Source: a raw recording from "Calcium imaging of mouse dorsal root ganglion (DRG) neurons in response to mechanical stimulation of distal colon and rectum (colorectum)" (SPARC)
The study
The authors keep mouse colorectum, spinal nerves and DRGs (T12 to S1) connected ex vivo in 32–34°C Krebs solution, stimulate the colorectum mechanically (distension, mucosal shear) and then chemically, and image whole ganglia to characterize colorectal afferents and map where they lie.

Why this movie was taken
It is one of many routine recordings across ganglia, animals and stimuli, not chosen for what it shows. It shows the L2 DRG of a male mouse, 20.8 weeks, zymosan group. VGLUT2 sensory neurons express GCaMP6f (brighter when calcium rises); widefield. The file name indicates mucosal shear, fluid flow along the colorectal lining (20–30 ml/min in the record); onset times are not recorded. Only a small share of the neurons serve the colon. Top: fluorescence, reduced in size. Bottom: same field, aligned, each spot's rise over its baseline relative to its surroundings (black none, white 4%), lightly smoothed in space and time; it hides field-wide changes, and focus shifts, movement or debris can light it up. Rings or crescents during shifts are probably dust. 175 frames, 0 to 34.8 s, one kept in 12, so brief events may be missed. Scale not recorded.

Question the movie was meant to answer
Do any neurons in this ganglion change their calcium signal during mucosal shear, and if so, which, where and when?

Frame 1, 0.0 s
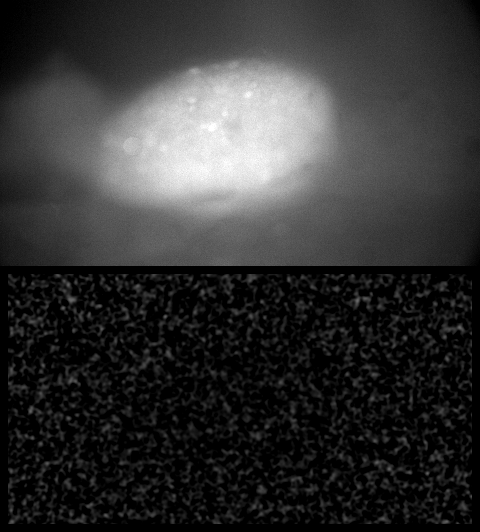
The L2 ganglion holds the cell bodies of sensory neurons whose axons split, one branch running to peripheral tissue and the other toward the spinal cord. Most serve skin, muscle or other targets; only a few should reach the colorectum, at L2 probably through the lumbar splanchnic nerves. Fluid flowing along the mucosa should deform those endings and open mechanically gated channels. If spikes then invade the soma, voltage-gated calcium channels open, and GCaMP6f brightens within a fraction of a second and fades over a second or more. The zymosan treatment, used elsewhere to make colorectal afferents hypersensitive, may lower their threshold, but one recording cannot show that.

At this moment the ganglion appears quiet. It glows as an oval body, mostly from the pooled resting GCaMP6f and autofluorescence of many out-of-focus somata, with a few compact bright spots standing out. These may be neurons with more indicator or higher resting calcium, so their brightness alone is not evidence of firing; the pale, sharply rimmed disc near one end could be a large soma or debris. The relative-rise map shows only fine speckle, equally present outside the ganglion, so no neuron is distinguishably active yet. Whether flow has begun is unknown.

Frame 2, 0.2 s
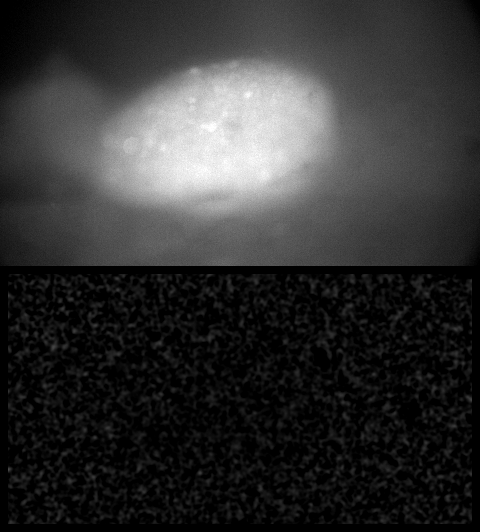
The ganglion's neurons remain quiet over these 0.2 s. No soma rises above its surroundings in the relative-rise map, and the speckle fades inside and outside the ganglion alike, so this is camera noise settling (probably more effective smoothing after the first frame) and not calcium falling in cells. The compact bright somata keep their places and stand out about as before, with no change in sharpness beyond frame-to-frame noise.

A spike burst in a soma near the surface should raise GCaMP6f within this interval, so either no such cell began firing strongly, or its rise is too small to see through the glow of out-of-focus neighbours. That does not separate absent flow from flow that fails to recruit these neurons.

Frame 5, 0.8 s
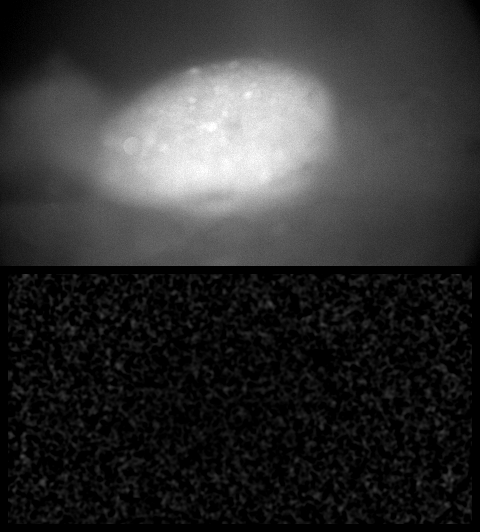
The ganglion's neurons show no detectable response over these 0.6 s. No soma-sized patch inside the ganglion brightens and persists in the relative-rise map. The speckle reshuffles from frame to frame and is, if anything, weaker over the ganglion than outside it, as expected where more light makes camera noise relatively smaller. The faint ring lying beyond the ganglion is probably dust, not a cell. The compact bright somata hold their places, and the slight blurring or sharpening of a few is no more than flicker or a small focus change.

Calcium usually clears from a sensory soma more slowly than the gap between these frames, so a strong burst in a superficial neuron should have left a visible trace. Single spikes, or activity in deep somata, could still go unseen. A neuron firing steadily might also escape, because its raised calcium could be counted as baseline. Whether the mucosa is yet under shear remains unknown.

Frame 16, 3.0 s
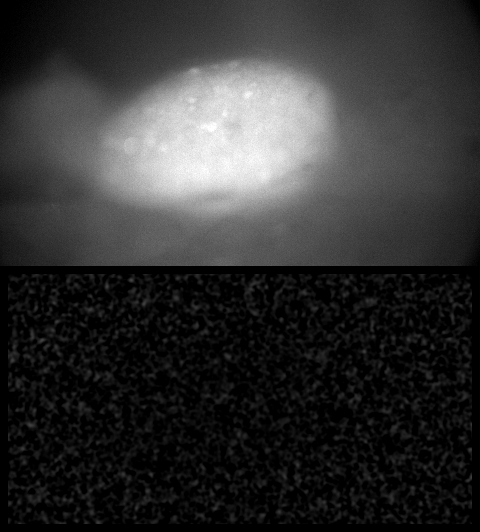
The ganglion's neurons stay below detection for most of these 2.2 s, but one may be starting to respond at the very end. A faint, soma-sized patch appears at 3.0 s just inside the margin at one end of the ganglion, beside a small dark mark; that spot had shown nothing at 2.6 s. It is no stronger than the largest chance speckle, so a calcium rise there is only a possibility. A slightly brighter fleck near the margin at 2.6 s is gone by 3.0 s and is no stronger than flicker elsewhere. The compact bright somata keep their places.

Conduction time is unlikely to explain the long silence. Most colorectal afferents are slow C or Aδ fibres, but even at about 0.5 m/s spikes would cover the few centimetres to the L2 ganglion in under a tenth of a second. Either flow has not begun, or it has not driven any visible neuron hard. The quiet stretch gives a few seconds of reference against which a later rise can be judged.

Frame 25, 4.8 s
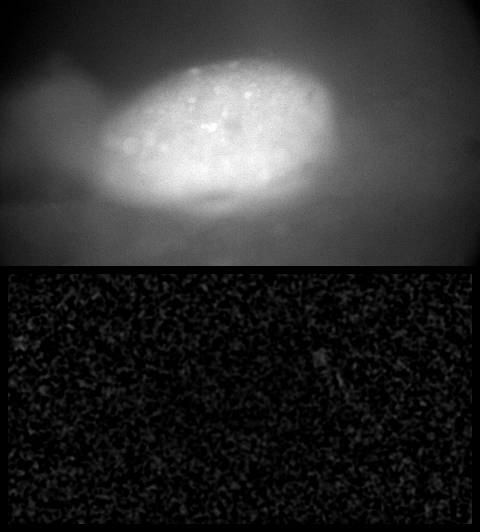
A neuron beside the dark mark, at one end of the ganglion, is probably taking up calcium in two small steps. Its soma-sized patch peaks at about 0.6% near 3.2 s, falls to half that by 3.8 s, then climbs again to about 0.7% at 4.8 s. Two weak bursts, the second arriving before the first had fully cleared, would give this shape. In other recordings of this ganglion, including one focused at a different depth, a compact cell at the same place brightens strongly, so a real soma, probably out of focus here, lies at this spot.

The tissue is also beginning a small sideways shift at 4.6 to 4.8 s, and a thin streak flickers along the border next to the patch at about 4.2 and 4.8 s. The shift cannot explain the first rise, which came more than a second earlier, though it may add to the second. Elsewhere, including the compact bright somata, the ganglion remains quiet.

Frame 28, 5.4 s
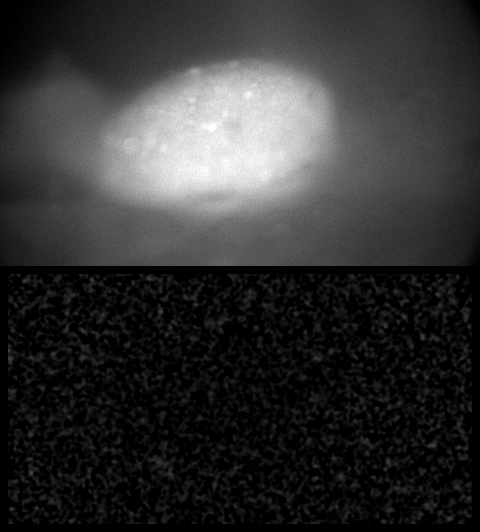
The whole ganglion has moved sideways by about 1% of the pale disc's width and stays in its new position, while the neuron beside the dark mark passes its peak and starts to lose signal. The displacement occurs between about 4.4 and 5.0 s. Another shear recording of this ganglion, and recordings from two other mice, show a displacement at nearly the same time, so it may mark the start of flow pulling on the tissue; the file itself does not record this.

The neuron's patch is strongest at 5.0 s, at about 0.8%, and has fallen to about 0.5% by 5.4 s. The streak along the border was stronger at 5.0 s and is gone by 5.2 s. The streak's abrupt loss suits an edge caught during the shift, whereas the patch declines over several frames in one place, as calcium being pumped out of a soma would. Because its first rise at about 3.2 s came before the shift, flow is unlikely to have started this cell's activity. No other soma shows a rise.

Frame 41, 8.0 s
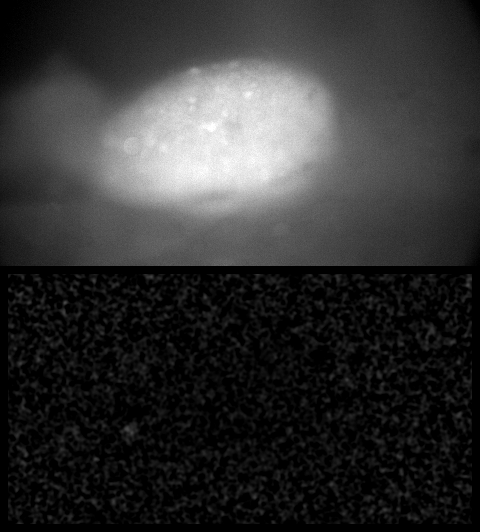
A second neuron is beginning to respond, near the pale disc. From 7.8 s a compact, soma-sized patch stands out inside the ganglion, about one disc-width from the disc's centre and not on it, and by 8.0 s local GCaMP6f fluorescence is about 1.4% above baseline. Until 7.6 s that spot was hardly above the speckle. Spikes reaching a soma could raise GCaMP6f this fast. The ganglion is not shifting at this moment, so a calcium rise is more likely than movement, although no new bright cell can be picked out by eye in the fluorescence.

Meanwhile the neuron beside the dark mark has cleared its calcium. Its patch faded step by step from 5.4 s and reached the level of the speckle by about 6.6 s, a fall of some 1.5 s from its peak that suits pumps and mitochondria removing calcium. A flicker there at 7.4 s is too weak to read. If flow began near 5 s, the neuron near the disc starts about 3 s later, which is late for a direct response to flow onset.

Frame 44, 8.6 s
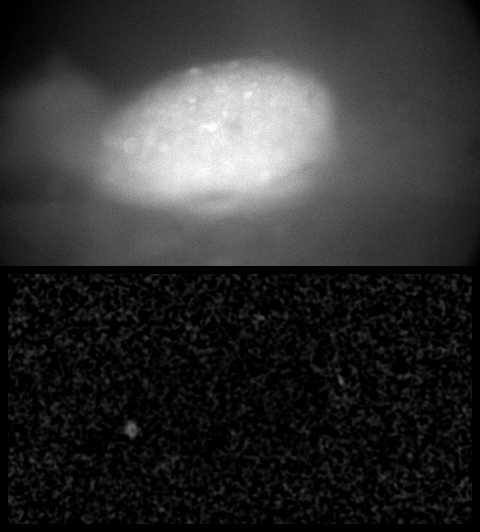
One neuron near the pale disc is now clearly responding. The patch seen from 7.8 s has grown in place into a compact, soma-sized spot at 8.6 s, the strongest rise in the map. Growth over about 0.8 s suits repeated spikes loading the soma with calcium faster than pumps and mitochondria clear it, with GCaMP6f summing successive spikes. Local fluorescence is about 2.5% above baseline, yet no new bright cell stands out by eye, as expected for a soma under the glow of its neighbours.

Thin streaks also appear along the ganglion's far margin by 8.2 to 8.6 s. They are unlikely to account for the patch: the ganglion as a whole does not shift at this time, the disc and the bright somata keep their places, and the patch brightens across a rounded area without the dark rim on one side that a displaced edge would leave. No other soma shows a convincing rise; the neuron beside the dark mark stays at baseline.

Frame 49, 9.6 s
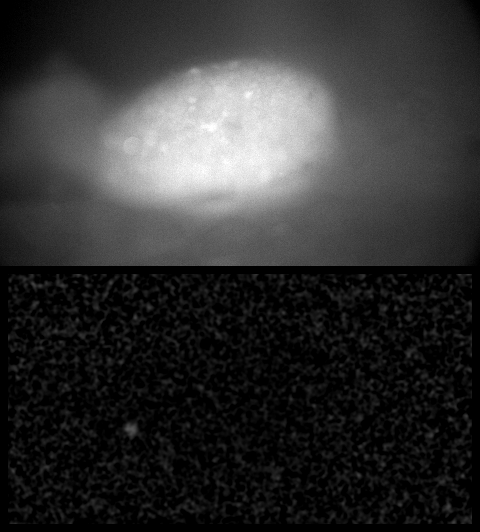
The neuron beside the pale disc is holding a raised calcium level. Its soma-sized rise was strongest at 8.6 to 8.8 s, fell by about a quarter by 9.4 s, and has stopped falling or turned slightly up at 9.6 s. GCaMP6f itself loses its signal within tenths of a second (half-time about 0.3 s at 20°C and 0.06 s at 37°C in vitro, PMC5138832), so the indicator alone should not hold the signal up for a second. Slow calcium removal from the soma, continued spiking, or both must do that, and the halt in the fall points to continued spiking.

The streak along the ganglion's far margin faded by about 9.2 s while the patch stayed, which again separates the two and favours a neuron.

No other neuron shows a convincing rise. A lone responder would suit sparse colorectal innervation, but spontaneous firing fits equally well without a known flow onset.

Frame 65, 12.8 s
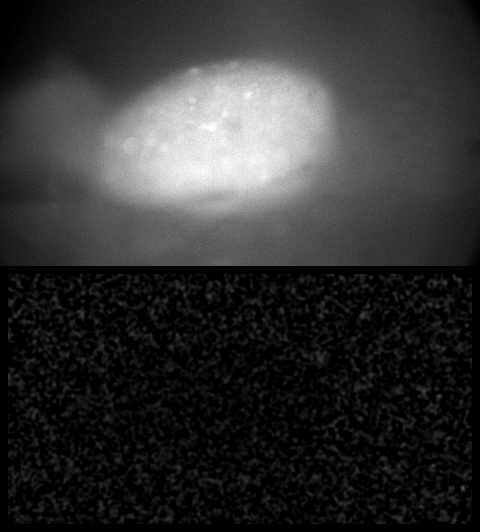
The neuron beside the pale disc fired again before it went quiet. Its calcium climbed to a second peak at 9.8 s, about nine-tenths of the first, then fell by half within 0.6 s, held a low plateau from about 10.4 to 11.4 s, and was back at baseline by 11.8 s. A single burst followed by clearance should decline smoothly, so at least two bursts, perhaps with sparse spikes during the plateau, explain the trace better. The steep falls show that this soma can clear much of its calcium in under a second. The whole episode lasted about 4 s, and its end could mean an ending that adapted, a brief stimulus, or spontaneous firing that stopped.

As that cell falls quiet, the neuron beside the dark mark becomes active again. Its patch rises from 11.6 s, reaches about 0.6% at 12.4 to 12.6 s, and is slightly lower at 12.8 s. No streak runs along the adjacent margin and the tissue makes no clear step, so renewed weak firing there is more likely than movement. Other somata stay quiet.

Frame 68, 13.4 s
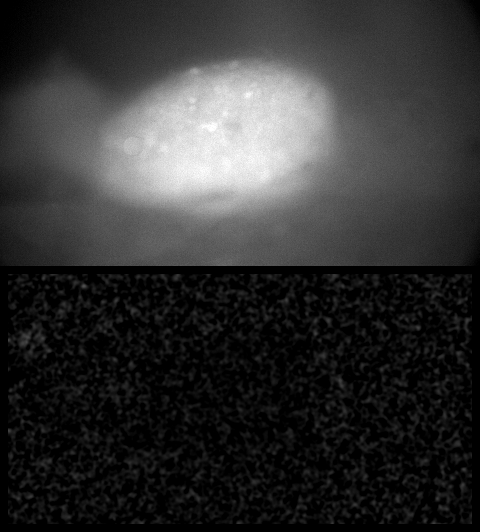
The neuron beside the dark mark loses part of its signal and then steadies, so it has probably eased its firing without stopping. Its patch falls from about 0.5% at 12.8 s to 0.35% at 13.2 s, close to the speckle, and is about 0.45% at 13.4 s. A soma receiving a few spikes every second would hover like this, because calcium is only partly removed between them.

A loose rise at the upper border of the dim tissue beyond the pale disc, stronger at 13.4 s, lies outside the ganglion, where no sensory somata are expected. It is broad and ragged, and the tissue there is so dim that noise or a tiny shift becomes a large relative change. Other recordings of this ganglion light up at the same corner, so it is most likely not a cell. It does not show that the ganglion has moved: the disc and the bright somata hold their positions.

The neuron near the disc stays at baseline, so nothing suggests renewed firing there.

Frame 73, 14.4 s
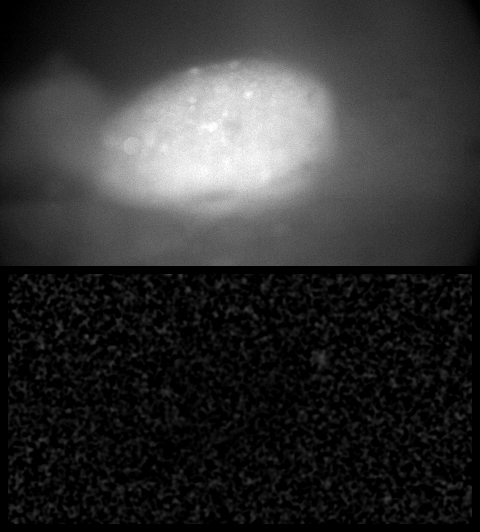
The neuron beside the dark mark picks up again, which now looks like a cell firing in weak, repeated bursts. Its patch strengthens from about 0.45% at 13.4 s to 0.7% at 14.2 s and is little lower at 14.4 s. A thin streak appears along the nearby margin at 13.6 s, weakens by 13.8 s and is lost by 14.0 s, while the patch goes on growing after the streak has gone. If a shift of the border produced both, they should have faded together. The ganglion itself barely moves over this second. Recurrence at one soma-sized spot with partial falls between is what intermittent spiking would give, as each burst adds calcium before the last has cleared.

The loose rise outside the ganglion fades into speckle by 14.4 s, in keeping with noise or border flicker in very dim tissue. The neuron near the disc and the compact bright somata remain quiet.

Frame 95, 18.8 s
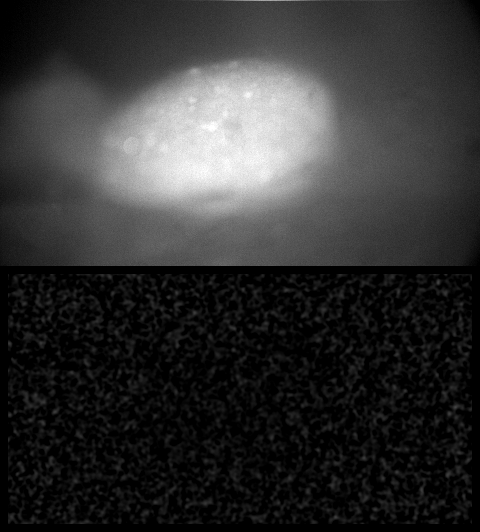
The neuron beside the dark mark ends a bout of activity that had lasted more than 5 s. Its patch dips to about 0.4% at 14.8 s, returns to nearly 0.7% at 15.6 to 15.8 s, then declines through 16.4 and 17.0 s and is gone by 17.4 s. A last weak burst followed by clearance over about 1.5 s fits this, and the cell then stays near baseline to 18.8 s.

At 15.8 s a broken streak along the adjacent margin and a loose rise in the dim tissue beyond the pale disc appear at the same moment. They do not make the patch an artefact. Over the recording so far the streak and the dim corner come and go independently of it, the streak returns alone at 17.4 s just as the patch vanishes, and the ganglion makes no step at either time.

The neuron near the disc has stayed at baseline since about 11.8 s. If mucosal flow is running, it is not visibly re-exciting that cell. Weak firing there, or activity in deep somata, could still be missed.

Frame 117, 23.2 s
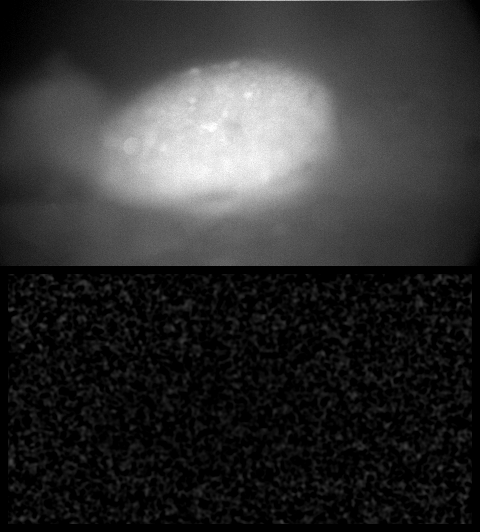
A third neuron, deeper inside the ganglion toward the end with the dark mark, probably gives a brief calcium transient. A small, compact spot appears at 20.0 s, peaks near 0.5% at 20.2 s and fades through 20.8 s, reaching the speckle by about 21.2 s. Local fluorescence rises by nearly 1% at the same moment. A fast rise with decay over about a second suits a few spikes in one soma. The rise is only about as strong as the largest chance speckle, but other recordings of this ganglion show similar brief rises at the same spot, during shear and during distension alike, which makes flicker unlikely and spontaneous firing plausible.

The neuron beside the dark mark shows only weak fluctuations, up to about 0.4% at 22.6 s, too small to separate from noise. The margins beside it stay mostly dark and the tissue is steady.

The neuron near the disc has not visibly fired again for over 11 s. Sustained strong drive from mucosal shear is unlikely in any visible soma here, though sparse spikes, or flow that has not started or has stopped, remain possible.

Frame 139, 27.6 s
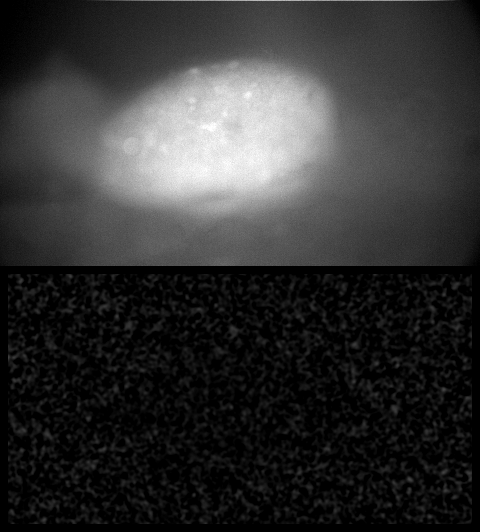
The small neuron deeper in the ganglion fires again, and soon afterwards the whole tissue steps sideways. That soma's spot rises between 25.0 and 25.2 s to about 0.6%, with local fluorescence up by about 1.6%, and is back in the speckle by 26.0 s. Such a short pulse suits a few spikes and quick clearance. A second faint spot, toward the other end of the ganglion, holds about 0.5% from 24.0 to 25.8 s; it may be another weakly active soma, with less support. Loose flecks light the far margin at about the same moment, so slight movement could add to these rises, but it would not produce compact spots well inside even tissue.

At 26.4 to 26.8 s the ganglion moves by nearly 1% of the disc's width, roughly reversing its displacement near 5 s, and a streak follows the far margin at around this time. Other shear recordings, from this and two other ganglia, also step at about 26.5 to 27 s, so this could be flow stopping. The neuron near the disc remains at baseline, as does the one beside the dark mark after a weak flicker at 25.4 s.

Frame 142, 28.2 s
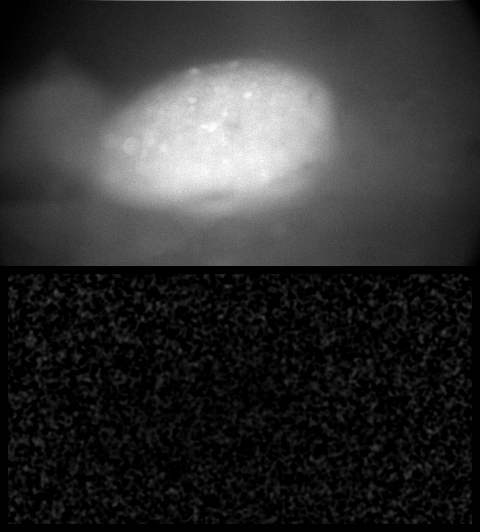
The ganglion's neurons stay quiet over these 0.6 s, and the small tissue shift seen from 25.4 s appears to have settled. No rounded, soma-sized rise persists inside the ganglion, and the far margin no longer carries a streak. The faint fleck near the small bright soma at the upper margin did not persist as distinct from the speckle. A burst there would probably have left calcium lingering for a second or more, so flicker explains it better. A slightly denser clump at 28.2 s lies in the dim tissue beyond the pale disc, where sensory somata are not expected, and is little stronger than the noise.

The neuron near the disc shows no renewed rise, and the compact bright somata keep their places. This short silence adds little about mucosal shear: absent flow, flow too weak to recruit visible neurons, and sparse spiking below detection all remain possible.

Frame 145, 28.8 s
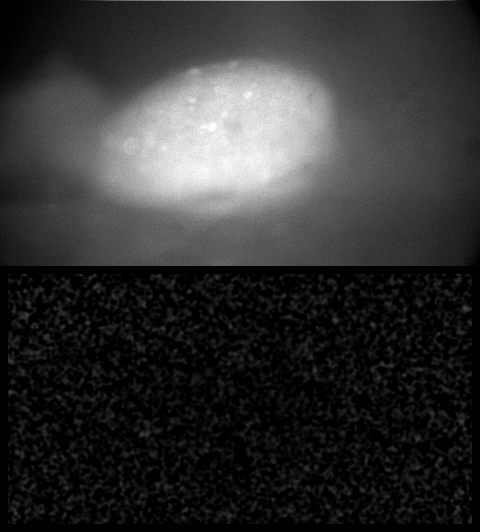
A soma next to the neuron that fired at 8 to 11 s may be starting a very weak calcium rise. A loose, roughly soma-sized patch appears at 28.6 s and is slightly clearer at 28.8 s, at about 0.5%. It lies about one soma-width from the earlier responder, farther into the ganglion, and that responder itself stays at baseline, so this would be a neighbour and not a second response of the same cell. Renewed spiking somewhere could begin this way, with a little calcium entering through voltage-gated channels, but flecks as strong lie outside the ganglion at 28.8 s, so chance is not excluded.

Movement is a weaker explanation, because the ganglion holds its position and its somata are as sharp as before. A faint fleck at the margin beyond the disc at 28.4 to 28.6 s has already gone. Growth or persistence in place would favour a cell. The other somata, including the one beside the dark mark, stay quiet.

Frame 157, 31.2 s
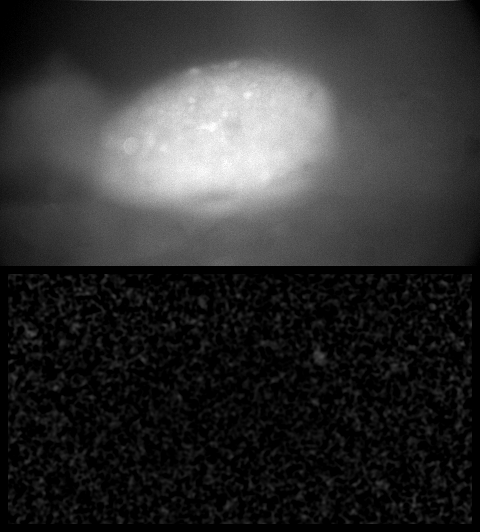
The neuron beside the dark mark is active again and accumulating calcium. Its soma-sized rise begins at 29.2 s, passes 0.7% by 30.0 s and reaches nearly 0.9% at 31.2 s, its strongest yet, with local fluorescence roughly 2% above its level before 29 s. Two seconds of persistence with gradual strengthening suit repeated spikes that add calcium faster than the soma clears it.

Movement is now an unlikely cause. The ganglion keeps the position it took at about 26.6 s, no streak follows the adjacent margin for long, and the change is a rounded brightening with no dark edge opposite it. If the sideways steps near 5 and 26.5 s mark flow starting and stopping, this rise begins after flow has ended, so shear need not be driving it.

The faint patch in the soma beside the earlier responder near the disc lingers to 29.6 s and is gone by 30.0 s. It never grew, so it remains only a possible weak transient. The other somata stay quiet.

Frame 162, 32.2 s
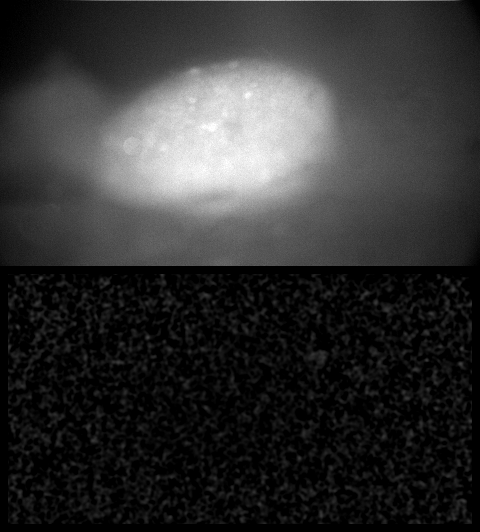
The neuron beside the dark mark passes its peak and loses part of its calcium, as a soma would while firing slows. Its rise is strongest at 31.4 s, at about 0.9%, then dims in place through 31.8 and 32.0 s to roughly 0.55% at 32.2 s. It has not reached baseline, so pumps and buffers are still working against residual calcium or a few continuing spikes. With the build-up from 29.2 s, more than 3 s of signal in one compact spot is the longest unbroken strong rise there so far.

Neither position nor focus changes beyond noise over this second, so the fall is better read as calcium leaving the cell than as tissue settling. The soma lies near the border and probably out of focus, which would make its rise look small.

A loose, partly ring-like rise at the ganglion's margin beyond the disc at 31.6 to 31.8 s is gone by 32.0 s, too brief and ill-defined for a soma. The neuron near the disc stays at baseline, and other neurons stay quiet.

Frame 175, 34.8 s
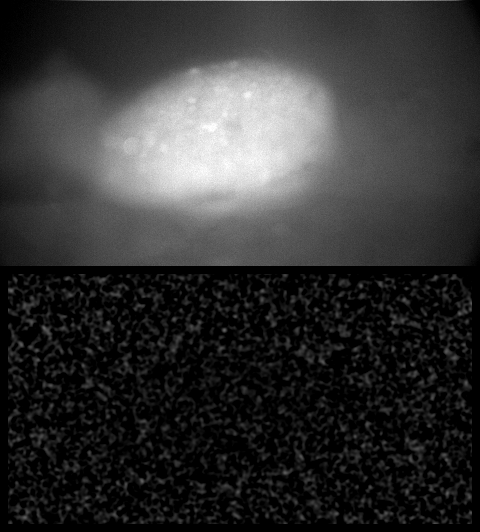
The neuron beside the dark mark keeps its calcium raised and then strengthens once more. Its patch holds at about 0.5 to 0.65% from 32.4 to 33.8 s and climbs to nearly 0.8% at 34.4 to 34.6 s. Partial decay followed by a new rise points to further weak firing on top of calcium not yet cleared. The soma beside the earlier responder near the disc also brightens again, from 32.8 s to about 0.6% at 34.6 s, in the same place as its faint rise at 28.6 to 29.6 s. That return makes a weakly active neighbour more believable, though it is close to the noise. By 34.8 s speckle strengthens across the whole map, probably because smoothing is less effective at the last frame, so the weaker patches then are not evidence of clearance.

The neuron that fired at about 8 to 11 s stays at baseline. The recording ends with that one strong episode, repeated weak activity beside the dark mark, brief pulses in a deeper soma, and no broad recruitment. The activity beside the dark mark began before the displacement near 5 s and continues after the one near 26.5 s, so it does not follow a plausible flow period.

